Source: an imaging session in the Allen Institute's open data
# A peak that comes one flash late: somatostatin cells in the visual cortex of a mouse that took a break

When a repeating picture is swapped for another, one might expect visual cortex to respond most to the first sight of the new one. Five of the seven strongly visual somatostatin neurons in this recording did something else. They gave the first flash a fairly ordinary response, then answered the second flash, three quarters of a second later, about 1.8 times as strongly. By then a working mouse had usually made its decision and earned its water, so reward would be the obvious explanation.

This mouse supplied the control. Midway through the hour it stopped working for almost 16 minutes, let 91 picture changes pass, and then resumed. The late peak survived the break. The same small patch of cortex also held two cells that behaved almost as opposites of the rest. They were silent for minutes, then produced very large bursts, which the pictures interrupted.

## The cells and the experiment

Somatostatin (Sst) neurons are one of the main classes of inhibitory cell in the cortex. From other work, those in the upper layers collect excitation from many nearby pyramidal neurons and return inhibition mostly to pyramidal dendrites. The excitatory synapses they receive start weak and strengthen with repeated use (Neuron 2015, PMC4305188). They also inhibit, and are inhibited by, interneurons that express vasoactive intestinal peptide (VIP) (eLife 2020, PMC7591255).

Here, eleven Sst-labelled cells were imaged with the calcium indicator GCaMP6f, 275 micrometres deep in primary visual cortex, around the lower part of layer 2/3. The mouse, a 147-day-old male, watched one of eight natural pictures flash for 250 ms every 750 ms, and earned water by licking when the picture changed. It knew the pictures from 16 earlier sessions. Occasionally a flash was omitted. Five minutes of grey screen came before and after the task, and ten repeats of a 30-second film ended the session.

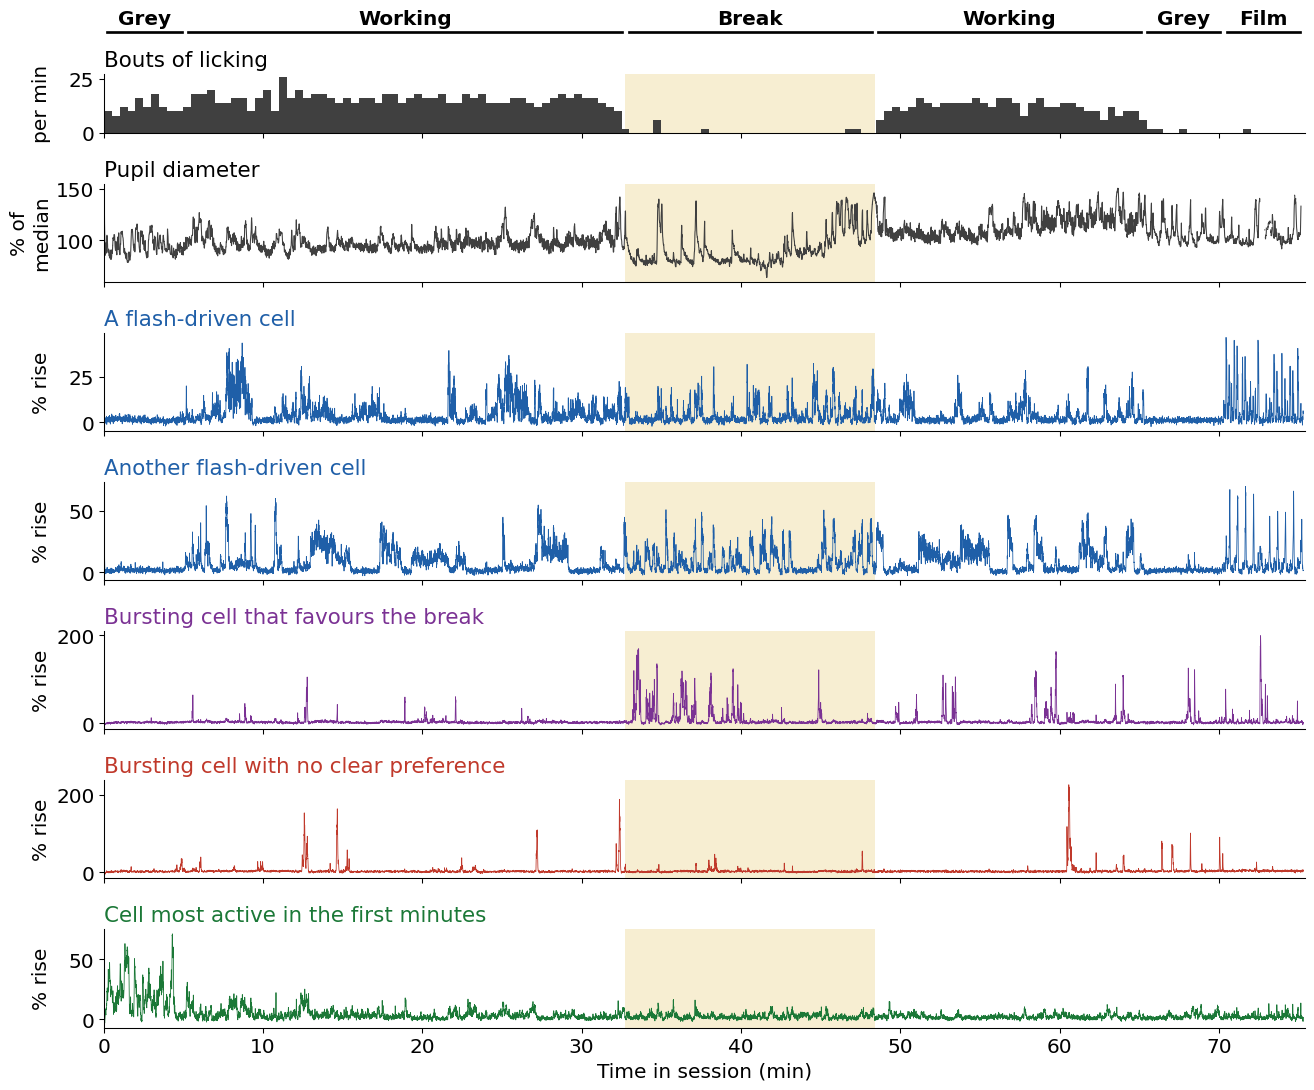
The figure shows the whole session, with licking, the pupil and five of the cells. The mouse worked for 28 minutes, paused, and worked for another 17. While working it caught 55 of 68 changes, with a median reaction time of 0.40 s. It was also impatient, licking about every four seconds, usually with a brief step on its running wheel. After a wait of at least three seconds it licked at 74% of changes, but also at 39% of unchanged flashes. During the break it caught no changes. It sat almost motionless for about 13 minutes, its pupil 14% narrower than before, and then spent three restless minutes with a wide pupil before licking resumed.

Signals are given as the percentage rise above resting fluorescence, with stray screen light and the glow of the surrounding tissue removed. A large background makes these percentages underestimates, so ratios are more informative than absolute sizes. A response is the rise from flash onset to 150–350 ms later.

## Seven cells follow the flashes, each with its own preferences

Nine of the eleven cells were excited by the flashes. Two responded by less than 1% on average and are described later. The other seven, called the flash-driven cells here, averaged 1 to 6%. They reached half their peak 125 to 175 ms after a picture appeared and peaked at 265 to 315 ms, just after it vanished.

Each responded to at least six of the eight pictures, but its best picture drove it at least three times as strongly as its worst. The seven cells had at least four different favourites, and their preferences were only weakly alike (mean correlation 0.22). A single flash's responses in the nine excited cells identified the picture 46% of the time on held-out trials, against 12.5% by chance.

The film showed the same individuality. All seven responded at repeatable moments (correlations between repeats of 0.47 to 0.79), and each was above half its peak for only 6 to 15% of the film. Those peaks were 1.5 to 4 times the peak for the cell's best picture, perhaps partly because calcium accumulates under sustained drive.

These neighbours therefore do not all report one average of local activity. Each probably samples a different mix of pyramidal cells, so different pictures should call up different patterns of inhibition.

## Five cells peak on the second flash of a new picture

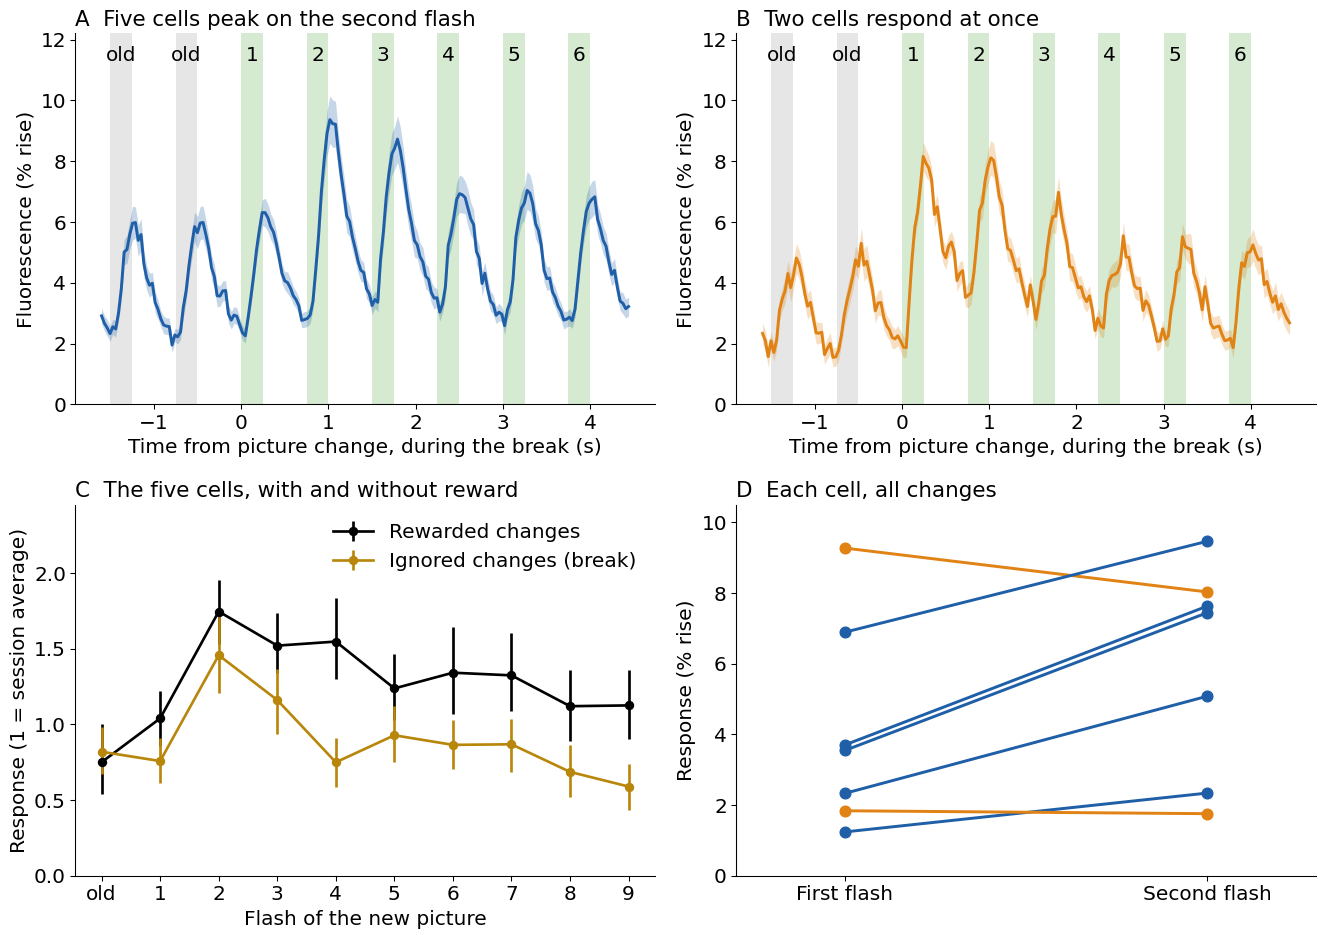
Across 157 changes, the seven cells together responded 1.45 times as strongly to the second flash of the new picture as to the first (95% interval 1.34 to 1.57). The second response was the larger on 75% of changes, and on average for all eight pictures. In 5,000 equally large samples of ordinary consecutive flashes, the ratio never exceeded 1.22.

The average conceals two behaviours. In five cells the second response was 1.4 to 2.2 times the first (panels A and D). The other two reacted immediately, doubling their response on the first flash relative to the old picture and rising no further on the second (panel B).

Reward and licking cannot explain the delay. The five cells' second response was 1.7 times the first on rewarded changes, and 1.9 times the first on the ignored changes of the break (panel C). During the break no water arrived, only one of these changes was followed by a lick, and the pupil changed by about 0.1% between the two flashes. In that state the five cells hardly registered the change when it happened. Their response was 0.82 of the session average for the last flash of the old picture, 0.76 for the first flash of the new one, and 1.46 for the second.

Behaviour mainly set the level on which the peak rode. Responses settled at about 1.2 of the session average after a reward and 0.7 in the break. In both cases, most of the excess over that level had gone by the fifth flash.

One observation limits the finding. The diffuse glow around the cells, which should come mostly from the axons and dendrites of many other Sst neurons, rose 1.8-fold on the first flash and scarcely further on the second. Prompt responders may thus be commoner in the wider population than two in seven. The late peak belongs to these particular cells, and it remained when the glow was left unsubtracted.

One plausible mechanism is synaptic facilitation. A new picture recruits a fresh set of pyramidal cells, whose synapses onto Sst cells would be weak on first use and stronger on the second. However, the facilitation in the study cited above was measured between spikes tens of milliseconds apart, and it would have to last far longer here. Alternatively, the change may briefly recruit other interneurons that hold the five cells down. Other work has found both depressing and sensitizing adaptation among Sst cells in this area (Nature Communications 2022, PMC8873261), which fits the split.

The late peak comes too late to contribute to a decision made at 0.40 s. My guess is that prompt Sst cells temper the first sight of a change, and these five then help to damp the repeats.

## Movement and arousal scale the visual response

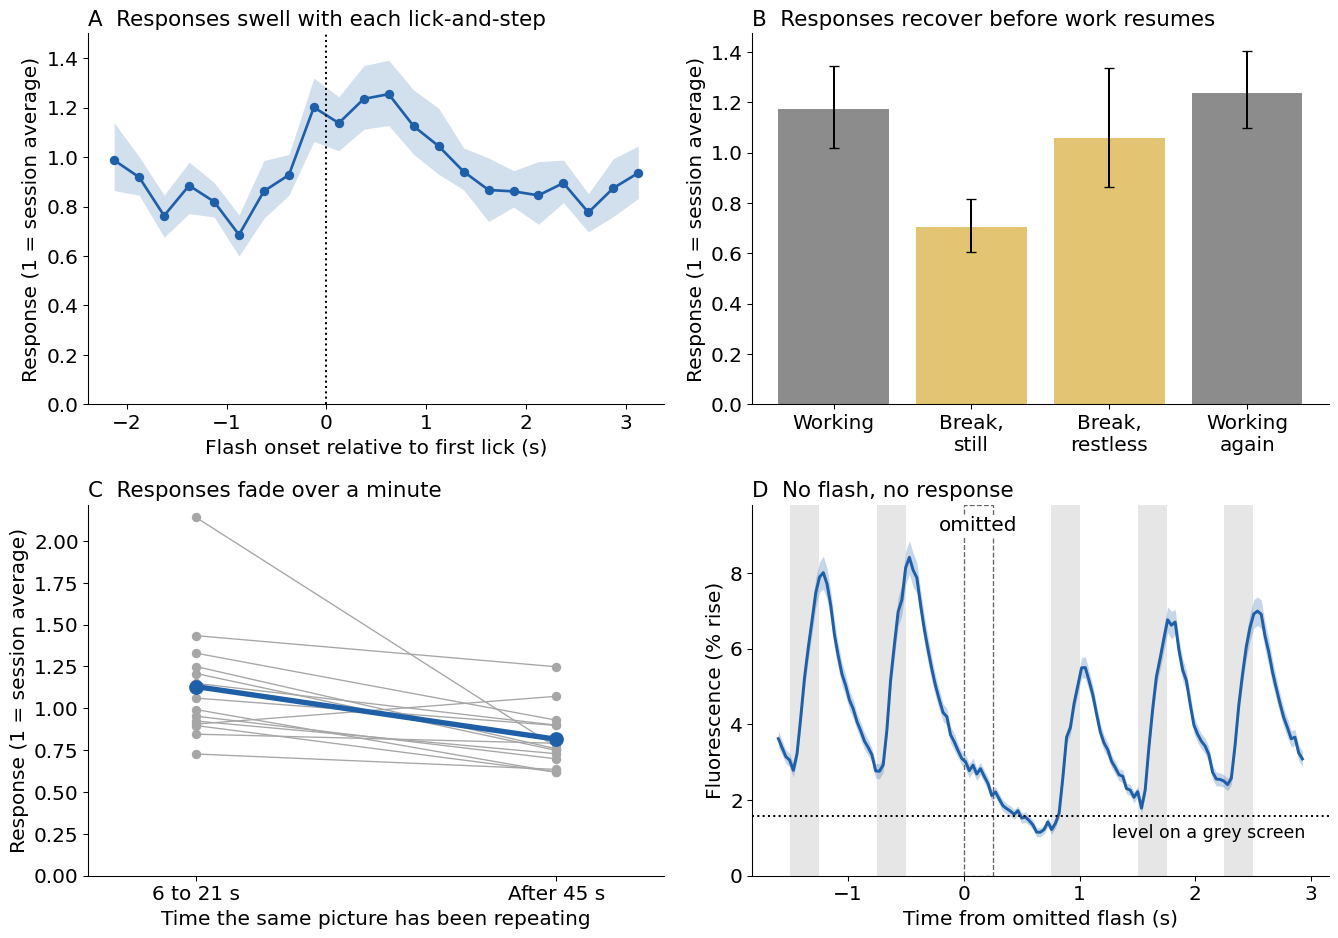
The mouse's habit of licking every few seconds left a matching rhythm in the flash-driven cells (panel A). The flash just after an unrewarded bout of licking began drew a response 1.51 times that to the same picture two flashes earlier, in the lull between bouts (interval 1.41 to 1.61; 499 bouts). Six of the seven cells showed this individually, and it lasted about a second. It was as large when the brain moved little under the microscope as when it moved more.

The lick itself is probably not the cause. A step on the wheel accompanied 91% of bouts, and licking added no predictive power once wheel movement and the other measures of state were known. Picture identity predicted 16% of the flash-to-flash variance in the pooled response on held-out trials. Adding either wheel movement or pupil size raised that to 27%, and all the measures together with repetition raised it to 33%.

Movement also raised activity with nothing to look at. Steps taken from rest lifted mean fluorescence by 1.2 percentage points during the task and by 0.7 ± 0.1 on the grey screen (45 steps), where four of the seven cells responded. Small fluctuations in the opening grey period also tracked pupil dilation (correlation 0.43).

The break showed a slower version of the same dependence (panel B). For flashes at comparable times after a change, responses were 1.18 of the session average in the first working period and 0.71 while the mouse sat still. They returned to 1.06 in the restless minutes and reached 1.24 once work resumed. Recovery thus began while the mouse was still ignoring the task, which points to arousal more than to task performance. The drop was not just a lack of steps, because it was still about a third among flashes with the wheel at rest. Gaze also shifted slightly during the break and may have contributed.

A simple disinhibition model predicts the opposite sign, with movement exciting VIP cells that then silence Sst cells. Earlier studies found that running instead increases Sst activity during visual stimulation and on a grey screen, though not in darkness (eLife 2016, PMC5030095; Neuron 2018, PMC5946730). This session extends that pattern to fidgets lasting about a second. Stronger pyramidal drive in the aroused state may outweigh any extra inhibition from VIP cells.

## Responses fade over a minute but hold over the hour

Premature licks postponed the next change, so this impatient mouse sometimes saw one picture for more than two minutes. That exposed a slow adaptation. In 14 runs lasting at least a minute, responses after 45 seconds were about a quarter smaller than those between 6 and 21 seconds, and they fell in 13 of the runs (panel C). The pupil also narrowed during these runs. Allowing for that and for movement left a decline of 18%. A change of picture restored the response, so the loss probably lies in the inputs carrying that picture, more than in fatigue of the Sst cells.

Over the hour, the group showed no run-down. Each flash-driven cell kept its picture preferences between the two working periods, with correlations of 0.82 to 0.99. Individual amplitudes did move: one cell doubled its response and another lost 37%. Those changes tracked changes in resting brightness (correlation 0.9 across eight cells), so slow drift of the focal plane explains them more simply than plasticity does.

## A missing flash draws no response

The flash-driven cells did not respond to the 162 omitted flashes. All seven continued to decay, and together they reached their grey-screen level before the next picture was due (panel D). They depend on the picture itself and do not carry on the learned rhythm.

The longer rest did not refresh them. The next flash drew a response 23% below average (interval 15 to 30%), once the calcium normally left over from the preceding flash is allowed for. Without that allowance the deficit was only 7%, within chance. It lay mainly in the five late-peaking cells. The flash before the gap was, for no known reason, 18% above average, which exaggerates the drop in the figure.

Both mechanisms proposed for the second-flash peak would fit. Facilitation could lapse during the gap. Also, VIP cells are known to ramp up during omissions of familiar pictures in this task (eLife 2020, PMC7043888), and they could be inhibiting Sst cells just as the next picture arrived.

## Two cells burst rarely, and the pictures interrupt them

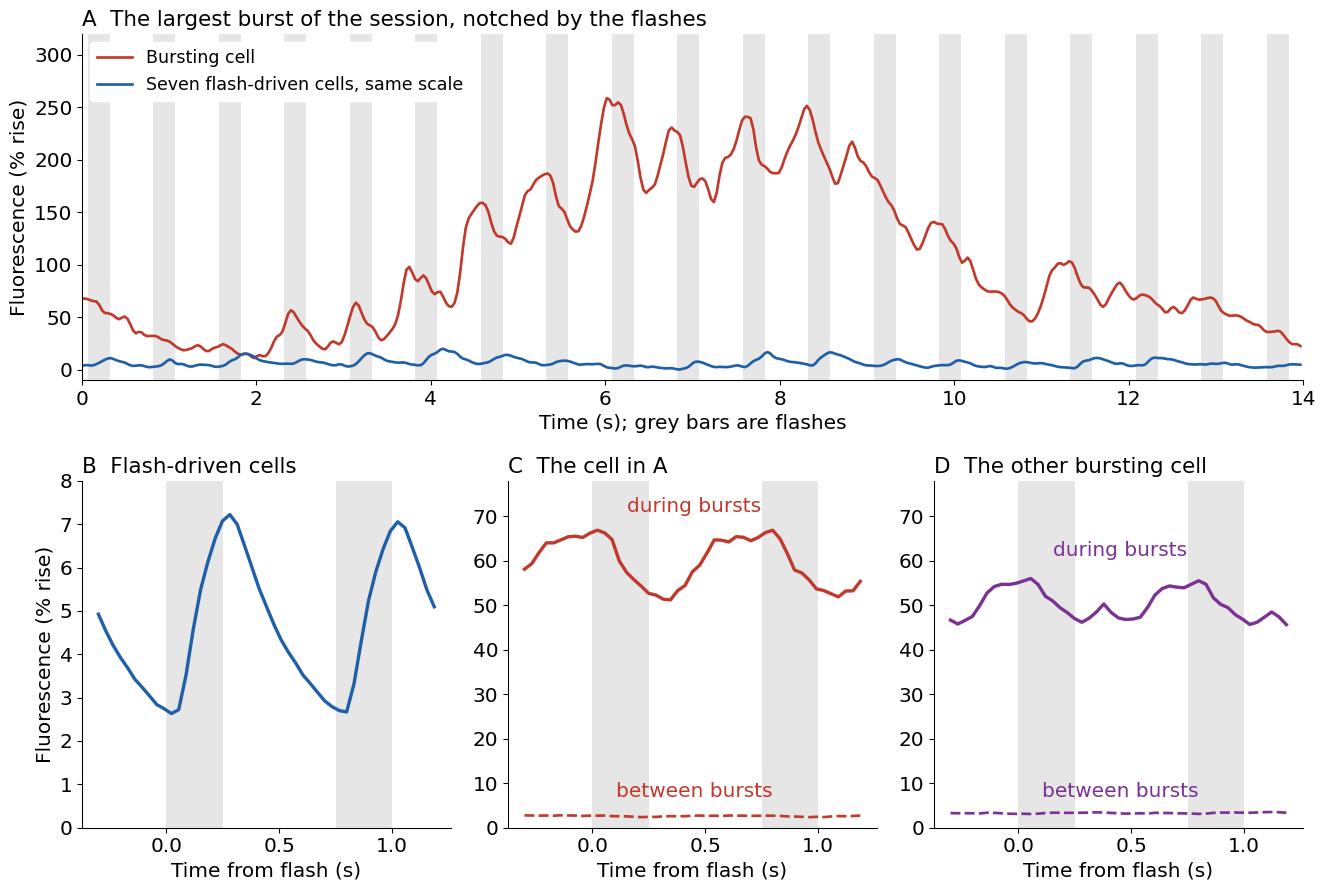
Averaged over the task, two cells appeared nearly unresponsive, yet they produced the largest signals in the recording. The first (red) had 25 bursts and the second (purple) 49, counting episodes that rose above 25%. Bursts typically lasted six seconds, and the longest lasted 30 seconds or more. Both cells reached peaks above 200% (panel A). They were bursting for only 4% and 10% of the session, and largely at different times (correlation 0.07). Bursts also occurred on the grey screen. They were not accompanied by comparable signals in the other cells or by much extra brain motion.

Within a burst, a visual influence appeared. Fluorescence fell during the flash and climbed back in the grey interval, in opposite phase to the flash-driven cells (panels B to D). The first cell dipped on 84% of 109 such flashes, losing on average 22% of its elevated signal. The second dipped on 75% of 312 flashes, losing 16%, although one picture failed to suppress it. Between bursts, the flashes had almost no visible effect. The likely reason is that pictures inhibit these cells all along, but calcium can reveal inhibition only when there is firing to suppress.

The second cell favoured the early part of the break. It was bursting for 28% of the still period, against 2% and 13% of the two working periods, but nearly all of that came in the first seven minutes. The picture mattered too. It was bursting for about 30% of the time that one particular picture was repeating, against 9% for the others, a bias seen both in the break and after work resumed.

During its bursts, the flash-driven cells responded 27% less than expected from the picture and the mouse's state, a shortfall never matched when the burst times were shifted at random. Four cells carried this effect, falling by 36 to 45%. One of them overlaps the bursting cell in the image, but the other three lie well apart from it. Bursts were commonest under the pictures that drove these neighbours least, so a lull in the neighbours may release the cell, rather than the cell silencing them. The first bursting cell had no such relation to its neighbours.

The identity of these cells is unknown. Suppression by familiar pictures, with recovery between them, is the published signature of VIP cells in this task, so they may share inputs with VIP cells. A rare Sst type that expresses chondrolectin is active in low arousal (Nature 2026, PMC13645642), which might suggest an identity for the second cell. Against that, it was silent in the minute when the pupil was narrowest, and its largest burst came during running. The mouse line also labels a few parvalbumin interneurons (Frontiers in Neural Circuits 2013, PMC3857604), and abnormal firing in indicator-filled cells cannot be excluded.

## The two weakly visual cells have other lives

One weakly visual cell, at the bottom of the first figure, was by far the most active cell in the opening minutes. Its fluorescence was more than 20% above rest for 38% of the first grey period, but for only 0.2% of the task and none of the final grey period. This activity subsided about 40 seconds before the first picture, so the pictures did not switch it off. Nor did the cell simply drift out of view: it dimmed, but its small flash response was steady across the hour. It was also the only cell to rise clearly during omissions, by about one percentage point. A guess is that it carries a signal tied to anticipation or to settling into the apparatus, although a passing reaction to the start of imaging would look similar.

The other weakly visual cell had brief events of its own. During the still period its activity tended to rise about a second after the pupil began widening (correlation 0.31). Of its 41 largest events, 18 fell within bursts of the break-favouring cell at the far end of the field, where about four would be expected by chance. That suggests a shared input reaching some Sst cells and passing over others.

## What this patch of cortex suggests

Eleven cells in one mouse cannot establish cell types or their proportions, and neither pyramidal cells, VIP cells nor inhibition itself was recorded, so the mechanisms above remain inferences. What the session shows is that one genetic label covers quite different signals within a single field of view. Most of these cells supply picture-selective activity that grows with movement, fades over a minute of repetition and stops when a picture fails to arrive. In five of them it peaks one flash after the scene changes, whether or not the animal acts on the change. A minority are active mainly in sporadic episodes, and in two of those the usual effect of a flash is to turn them down.

